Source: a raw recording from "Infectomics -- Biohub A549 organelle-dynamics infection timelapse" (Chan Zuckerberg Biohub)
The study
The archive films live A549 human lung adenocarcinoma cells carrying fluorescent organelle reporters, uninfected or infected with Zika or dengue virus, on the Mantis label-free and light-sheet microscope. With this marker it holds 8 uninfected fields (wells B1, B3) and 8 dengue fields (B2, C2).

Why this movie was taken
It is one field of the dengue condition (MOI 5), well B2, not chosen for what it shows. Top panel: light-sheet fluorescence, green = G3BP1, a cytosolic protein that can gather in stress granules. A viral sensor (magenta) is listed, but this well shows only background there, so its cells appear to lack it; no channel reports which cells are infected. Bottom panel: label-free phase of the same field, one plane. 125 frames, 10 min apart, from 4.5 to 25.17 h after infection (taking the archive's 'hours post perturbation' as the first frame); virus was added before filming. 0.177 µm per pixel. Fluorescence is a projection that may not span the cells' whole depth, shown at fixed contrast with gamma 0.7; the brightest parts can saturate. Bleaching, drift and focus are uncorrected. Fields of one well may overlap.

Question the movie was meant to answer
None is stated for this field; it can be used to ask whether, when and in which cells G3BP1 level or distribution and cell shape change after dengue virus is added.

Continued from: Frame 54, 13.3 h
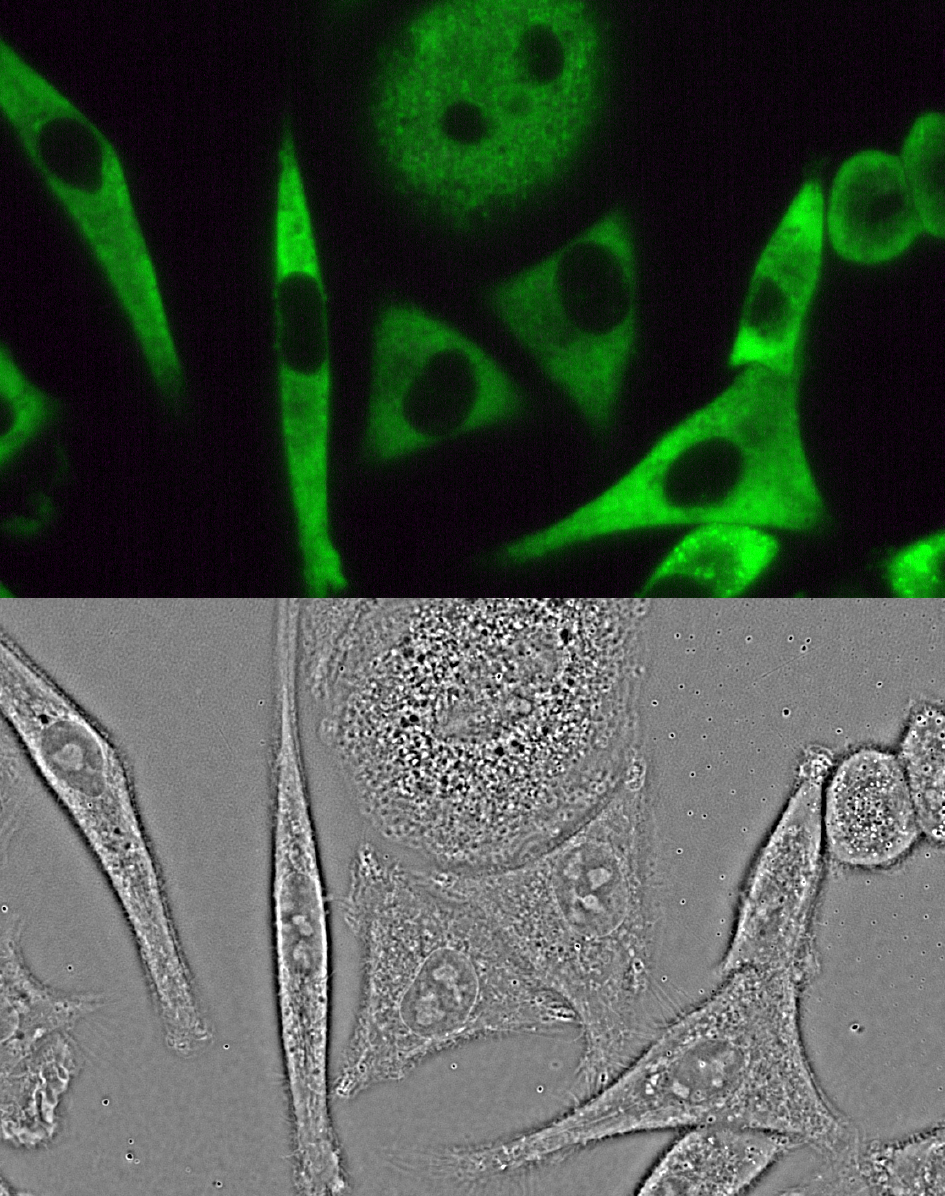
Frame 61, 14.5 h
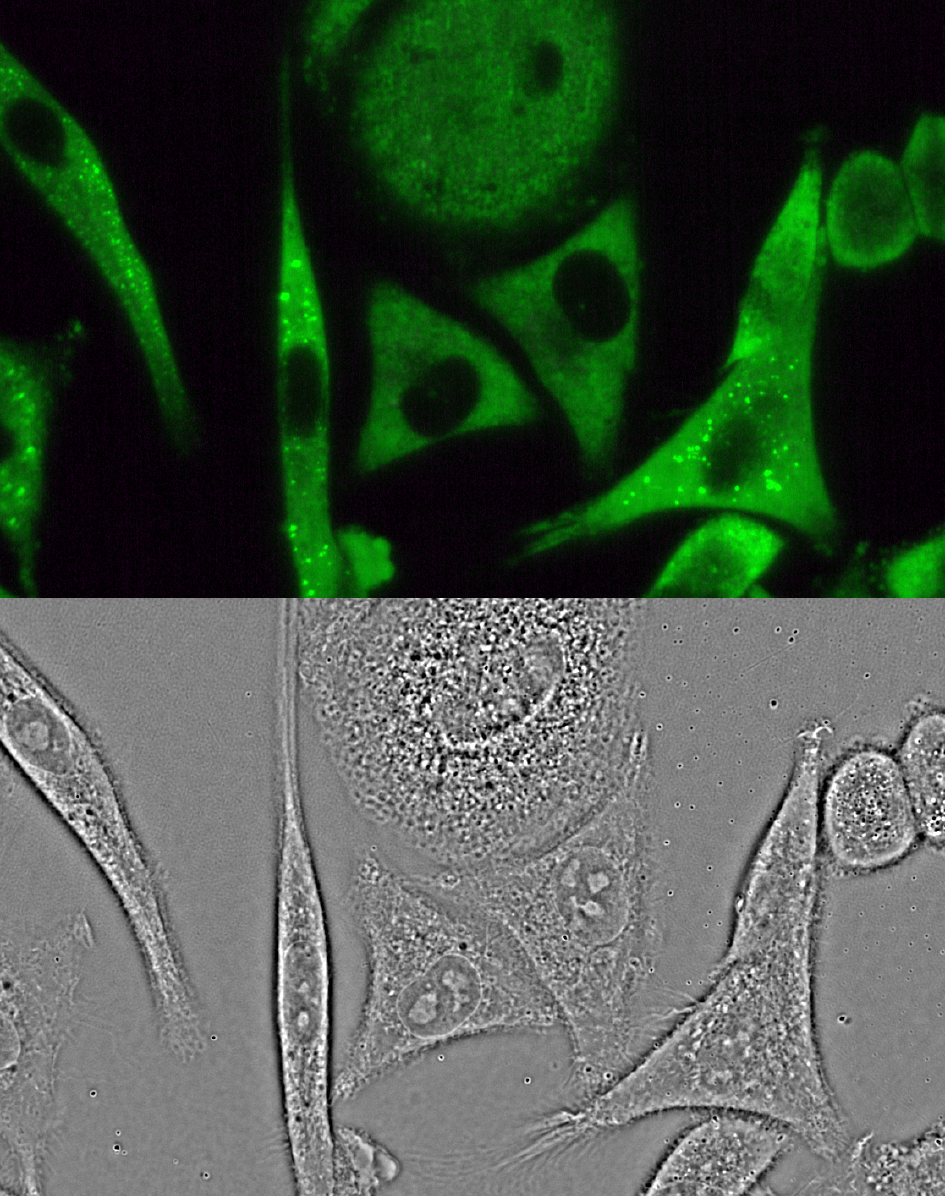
G3BP1 condensation is now cycling in the leftmost spindle cell: after about 3 h smooth, it regains puncta at 13.7–13.8 h and keeps them through 14.5 h. Such re-entry argues against permanent viral blockade of granules there and fits renewed PKR-eIF2α signalling after GADD34-PP1 feedback, though neither is measured. Sporadic oscillating granules have also been noted in dengue-infected Huh7 cells (PMC5225315).

Onset is abrupt, within one 10-min step, so assembly seems switch-like once a threshold is crossed. The curved neighbour goes from smooth cytosol at 13.3 h to clear puncta throughout by 13.5 h, and these persist and brighten. The central spindle cell, smooth until now, follows between 14.2 and 14.3 h and holds large, bright granules by 14.5 h; the left-margin cell shows new puncta at 14.5 h, still to be confirmed. Conversely, the lower-edge cell loses most puncta by 13.8–14.2 h, ending a response of more than 3 h, and the corner cell's large clumps disperse between 14.0 and 14.3 h. The cluster cells stay smooth.

Motility continues in granule-bearing cells: the central spindle cell opens ruffles on alternate flanks, and the left-margin cell respreads.

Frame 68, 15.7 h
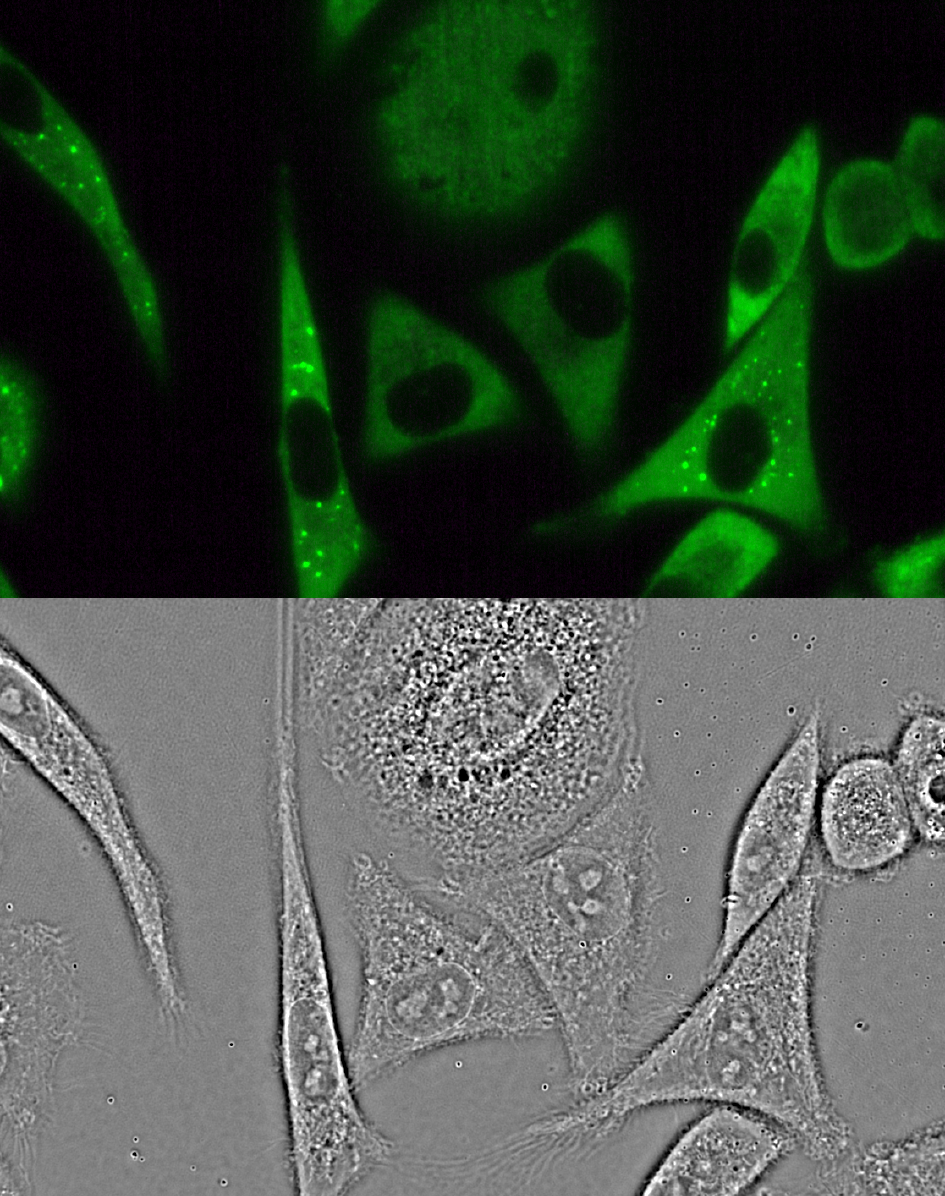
Stress granules are now persisting in four cells at once. The central spindle cell, new at 14.5 h, keeps large G3BP1 granules on both sides of its nucleus for the whole interval, and the left-margin cell keeps its puncta, confirming that candidate. The leftmost spindle cell exchanges many fine specks for fewer, larger puncta by 15.3–15.7 h. Condensates probably fuse and coarsen as microtubule transport brings them together, although the fading of thin cell edges suggests a focal shift that could hide small ones. The curved neighbour retains granules mainly around its nucleus. Translation initiation is probably still restrained in these cells, whereas both triangular cluster cells stay smooth.

Granule-bearing cells still remodel: the central spindle balloons its side ruffle at 14.7 h, collapses it by 14.8 h, then broadens its lower end as its nucleus shifts that way. The upper daughter, without clear granules, draws its rear off the curved neighbour into a compact spindle, with a brief ruffle at its tip at 15.2–15.3 h.

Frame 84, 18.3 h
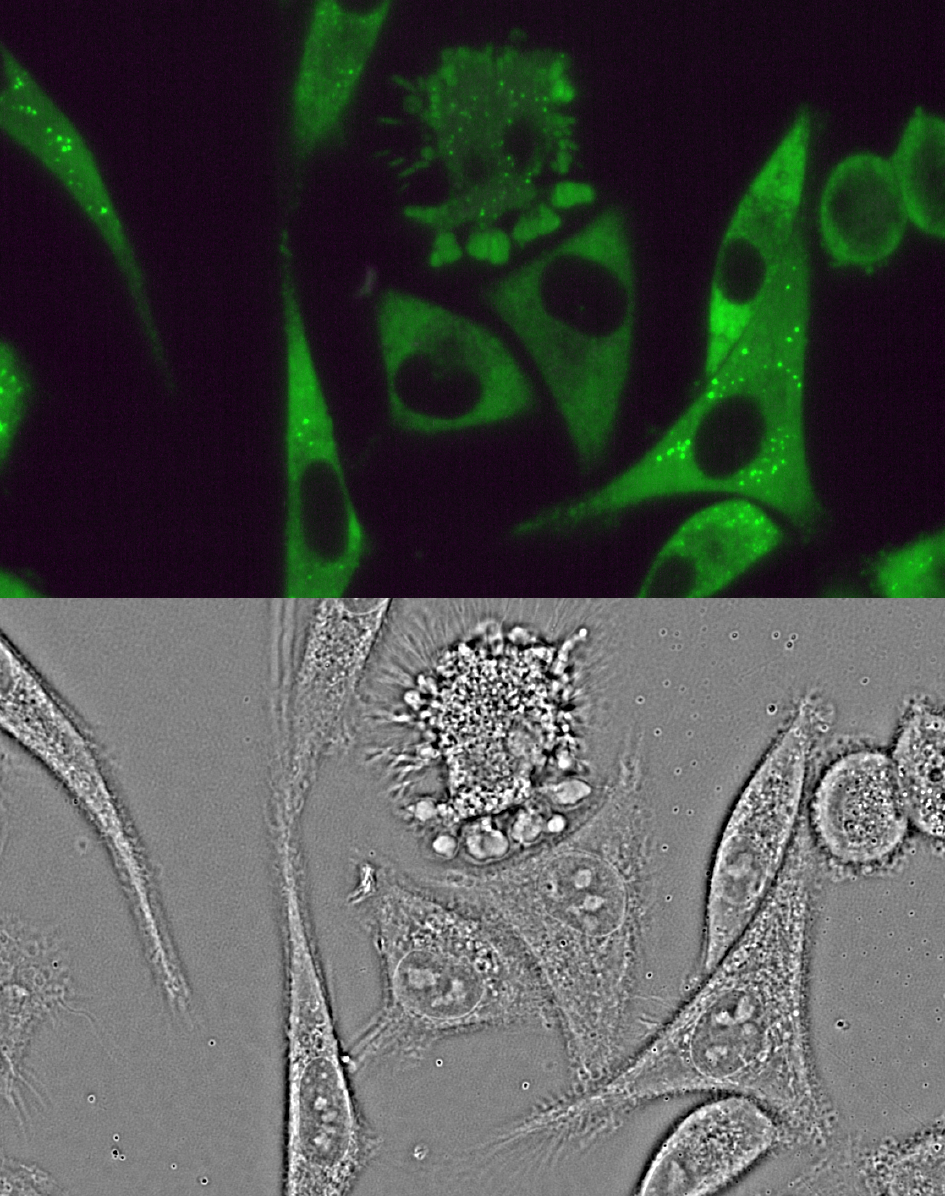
The giant cell is probably dying, most likely by apoptosis, after first condensing G3BP1. Its cytoplasm is grainy at 17.0 h and holds distinct puncta by 17.3 h, which brighten through 18.0 h while it is still fully spread. At 18.2 h it has pulled in its margin within 10 min, its puncta still bright, and by 18.3 h it has shrunk further, with radiating retraction fibres and G3BP1-filled blebs around its edge. In apoptosis, caspase-cleaved ROCK1 drives such actomyosin contraction. The blebs still hold G3BP1, so the membrane has probably not ruptured. Persistent puncta and such large blebs make mitotic rounding less likely, but the next frames must decide. Stress preceded collapse here by about an hour; it need not have caused it.

The other granule-bearing cells stay spread. The curved neighbour and leftmost spindle keep their puncta, the lower-edge cell regains them by 18.3 h, and the central spindle loses most of its large ones after 17.8 h. The left triangular cell stays granule-free but gathers vesicles beside its nucleus, which becomes notched there; remodelled ER from dengue replication is one guess. The upper daughter compacts by 16.8 h, then re-elongates along its neighbour.

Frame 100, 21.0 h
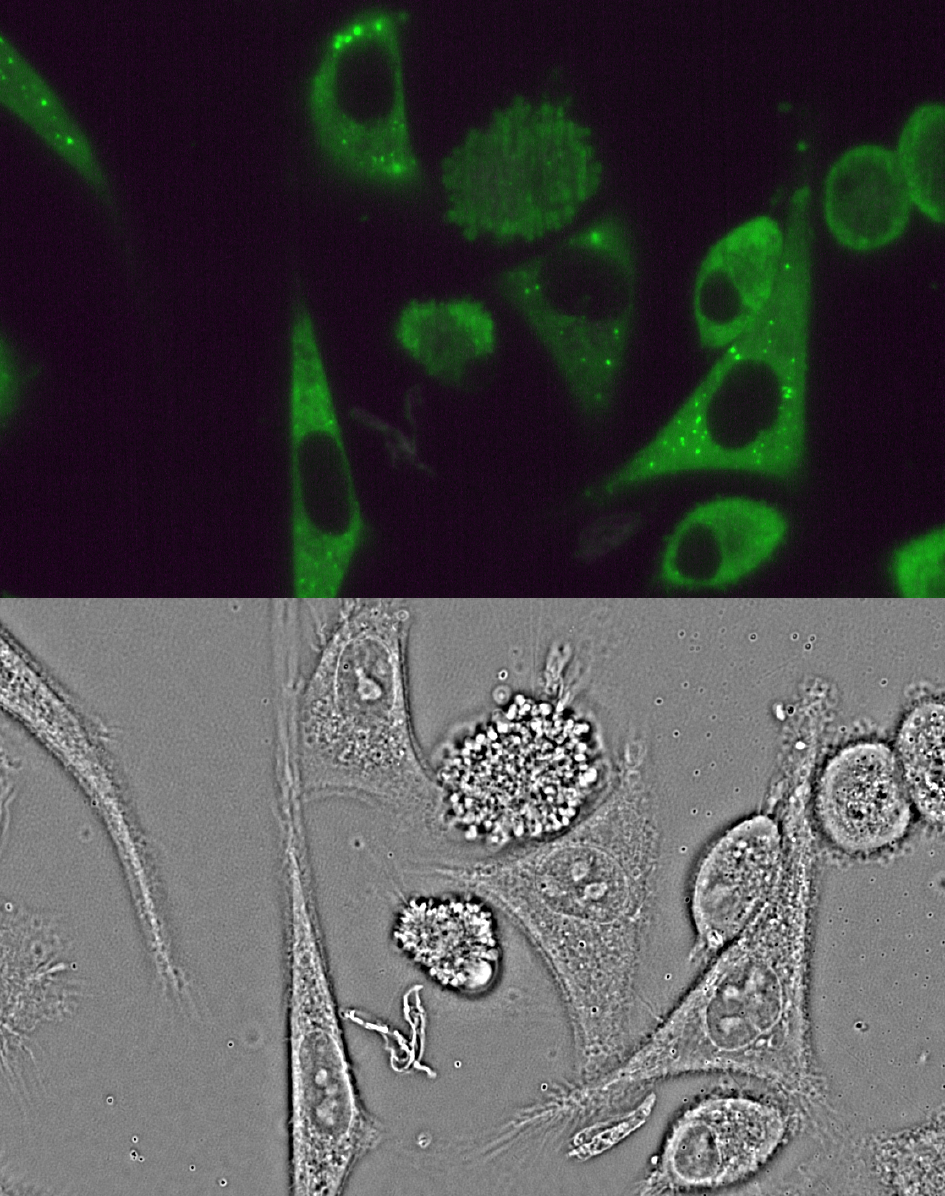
Two cells are now dying, in contrasting G3BP1 states. The giant cell pulls in its large blebs and becomes a compact, knobbly ball by 20.2 h, losing its puncta and nuclear shadow. It neither divides nor respreads, which supports apoptosis over mitosis. The left triangular cell, which had dissolved its granules by about 12 h, draws in its edges and shrinks its nuclear shadow at 18.8 h, throws out large blebs only 10 min later, at 19.0 h, and is a small ball by 20.2 h. It shows no granules just before collapse, so they are not a required last step to death. Dengue-driven caspase activation is plausible, but infection is unreported.

Its surviving neighbour, the right triangular cell, previously smooth, forms fine foci by 20.2 h and clear puncta by 20.5–21.0 h, perhaps in response to its own infection or to dying neighbours. The cell entering at the top edge gathers larger granules. The curved neighbour sustains its granules and the lower-edge cell clears its own by about 20 h. The central spindle cell, nearly clear by 19–20 h, shows fine specks again by 21.0 h, so it too may be re-entering the response. The upper daughter recoils into an ovoid by 19.3 h without clear granules.

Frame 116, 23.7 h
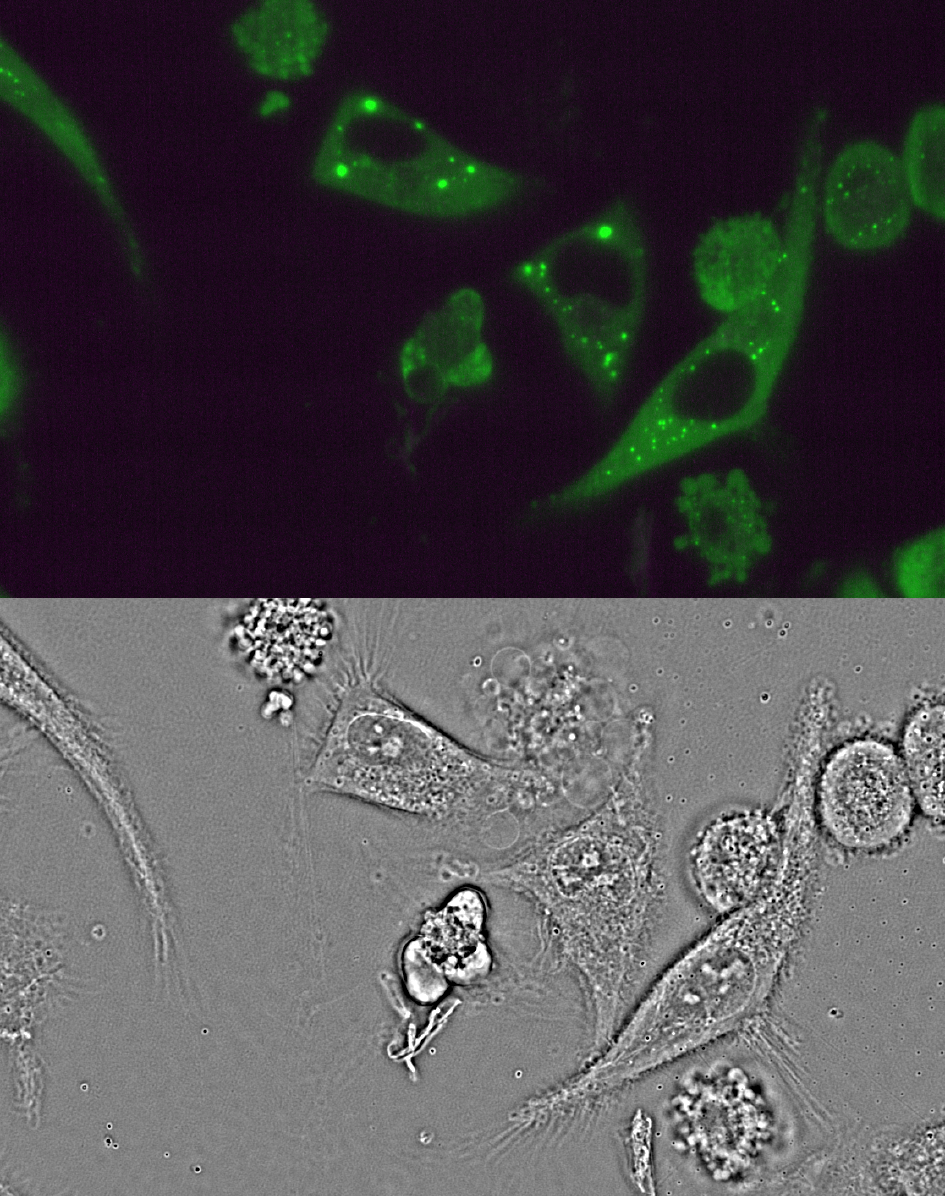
Death is now spreading, and the first dying cell has ruptured. The giant cell keeps G3BP1 in its blebbed ball through 23.5 h, then loses essentially all of it within 10 min, by 23.7 h, leaving pale, swollen vesicles. Its membrane has probably failed, releasing cytosol: secondary necrosis after apoptosis, in a culture with no phagocytes. The central spindle cell regains bright puncta by 21.7 h and vanishes by 22.8 h as a blebbing body appears at the top edge, where its process led; it probably recoiled there. The lower-edge cell collapses into blebs between 23.3 and 23.5 h without clear granules beforehand. The upper daughter rounds, roughens and loses its nuclear shadow by 23.0–23.5 h, probably dying, though mitosis remains possible.

Survivors show more condensation. The right triangular and top-edge cells gather larger, brighter granules, probably by fusion and continued recruitment, and the rounded pair develops clear puncta by 22.5 h. The curved neighbour keeps its granules while elongating, so granules do not predict imminent death.

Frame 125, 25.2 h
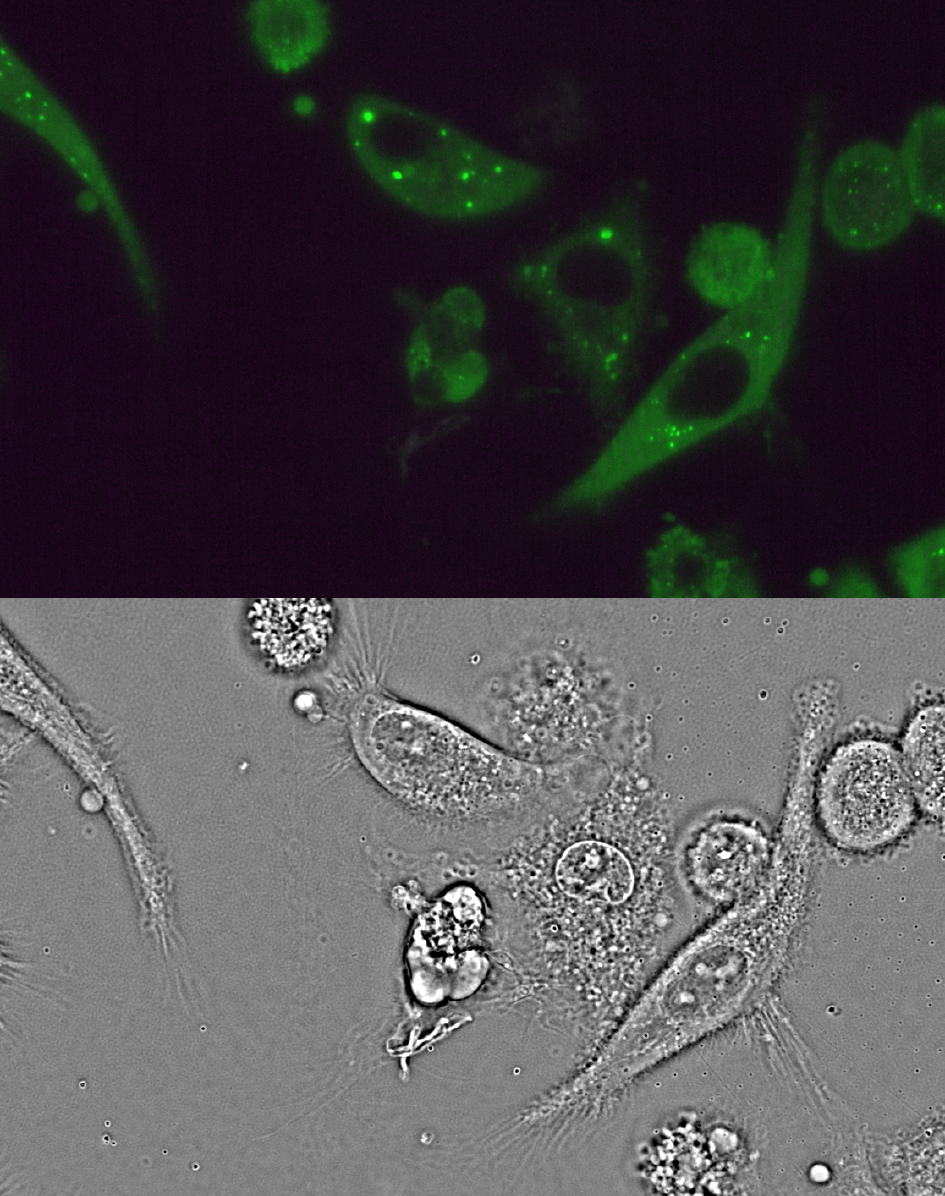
The right triangular cell is probably dying in a different way from its rounded, blebbing neighbours. Within 10 min, by 23.8 h, its cytoplasm turns coarse and its edges fray while it stays spread, and by 24.7 h its nucleus has a hard, sharply drawn outline. Its diffuse G3BP1, steady until 23.7 h, then falls by about a third by 25.2 h, against roughly a tenth in the curved neighbour, so bleaching alone cannot explain it. Its granules stay in place but dim by about half, so this is not a selective loss of soluble protein. A slow leak that also draws down the condensates, protein breakdown or a focal shift could each contribute. The giant cell emptied within 10 min, so this membrane has probably not ruptured outright; permeability is not measured.

The lower-edge cell throws out more blebs and sheds G3BP1-filled fragments by 24.2 h, supporting apoptosis. The upper daughter stays round without furrowing, which weakens the mitosis reading but does not exclude arrest.

The top-edge cell draws in its corners by 24.2 h, keeping its granules. The curved neighbour and rounded pair show fewer puncta by 25.2 h, through dissolution or a focal shift. Condensation and death are thus widespread but only loosely linked, and infection remains unreported.

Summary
G3BP1 stays dispersed in the cytosol while mRNAs are being translated. When initiation stalls, it can condense with released mRNA into stress granules. At 4.5–7.8 h these A549 cells kept G3BP1 largely smooth while they ruffled and reversed polarity, and one divided (rounding at 5.8–6.0 h, furrow at 6.3 h, daughters by 6.5 h). From 8.0–8.2 h, G3BP1 condensed cell by cell: first in the left triangular cell, then the leftmost spindle (9.8 h), the lower-edge cell (10.7 h), the corner cell (12.2 h), the curved neighbour (13.5 h) and the central spindle (14.3 h), often within one 10-min step. Several cells dissolved their granules and some re-formed them, still crawling meanwhile. Collapse began at 18.2 h in the giant cell and 18.8 h in the left triangular cell, with blebbing that suggests apoptosis. More cells followed, the giant cell had probably ruptured by 23.7 h, and the right triangular cell was probably dying, still spread, by 25.2 h. The curved neighbour and leftmost spindle survived to the end. PKR-eIF2α signalling is a plausible trigger, but the film does not measure it, and in dengue-infected Huh7 cells eIF2α phosphorylation stayed basal (PMC5225315).

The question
Partly. G3BP1 distribution clearly changes: it is essentially smooth at 4.5 and 7.3 h, punctate in the left triangular and leftmost spindle cells at 10.3 h, in four other or re-entering cells at 15.7 h (including that spindle again), and in most survivors at 25.2 h. Filming alone does not explain this: bright foci per cell area rise roughly ninefold or more in this and two other dengue fields but stay low in three uninfected fields of well B1. Condensation is therefore associated with the dengue wells, though with one control well sampled. Shape also changes, with blebbed balls and a fraying cell replacing spread cells after 18.2 h; death is not unique to dengue, as an uninfected field also loses a spread cell. Level is not answered, because the reporter dims in all fields and bleaching is uncorrected; only abrupt or cell-specific losses, as in the giant cell, suggest real loss of protein. Which cells are infected is not answered either, since no channel in this well marks it.

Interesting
1. Granules cycle. The leftmost spindle forms puncta at 9.8 h, clears them by 10.7 h and regains them by 13.8 h; the central spindle forms them at 14.3 h, is nearly clear by 19–20 h and regains them by 21.7 h. This could reflect PKR activation opposed by GADD34-PP1 feedback. I am fairly sure of the cycle, though focal shifts add noise, and unsure of the mechanism. Volumetric imaging with a translation reporter, PKR knockout and GADD34 inhibition would test it.

2. Granules do not predict death. The left triangular cell collapses about 7 h after clearing its granules, whereas the curved neighbour lives more than 11 h after forming them. I am confident for these cells, but few cells were followed. Tracking many cells with infection and caspase reporters, with and without G3BP1/2, would test whether granules protect.

3. The right triangular cell dies unlike its blebbing neighbours. It coarsens abruptly at 23.8 h while staying spread, then loses about a third of its diffuse G3BP1 by 25.2 h as its granules dim by about half. A slow leak that also depletes the condensates would fit, whereas the ruptured giant cell emptied within 10 min. I am sure of the different shape and unsure of the cause. Propidium iodide, volumetric imaging, and caspase or MLKL inhibition would test it.

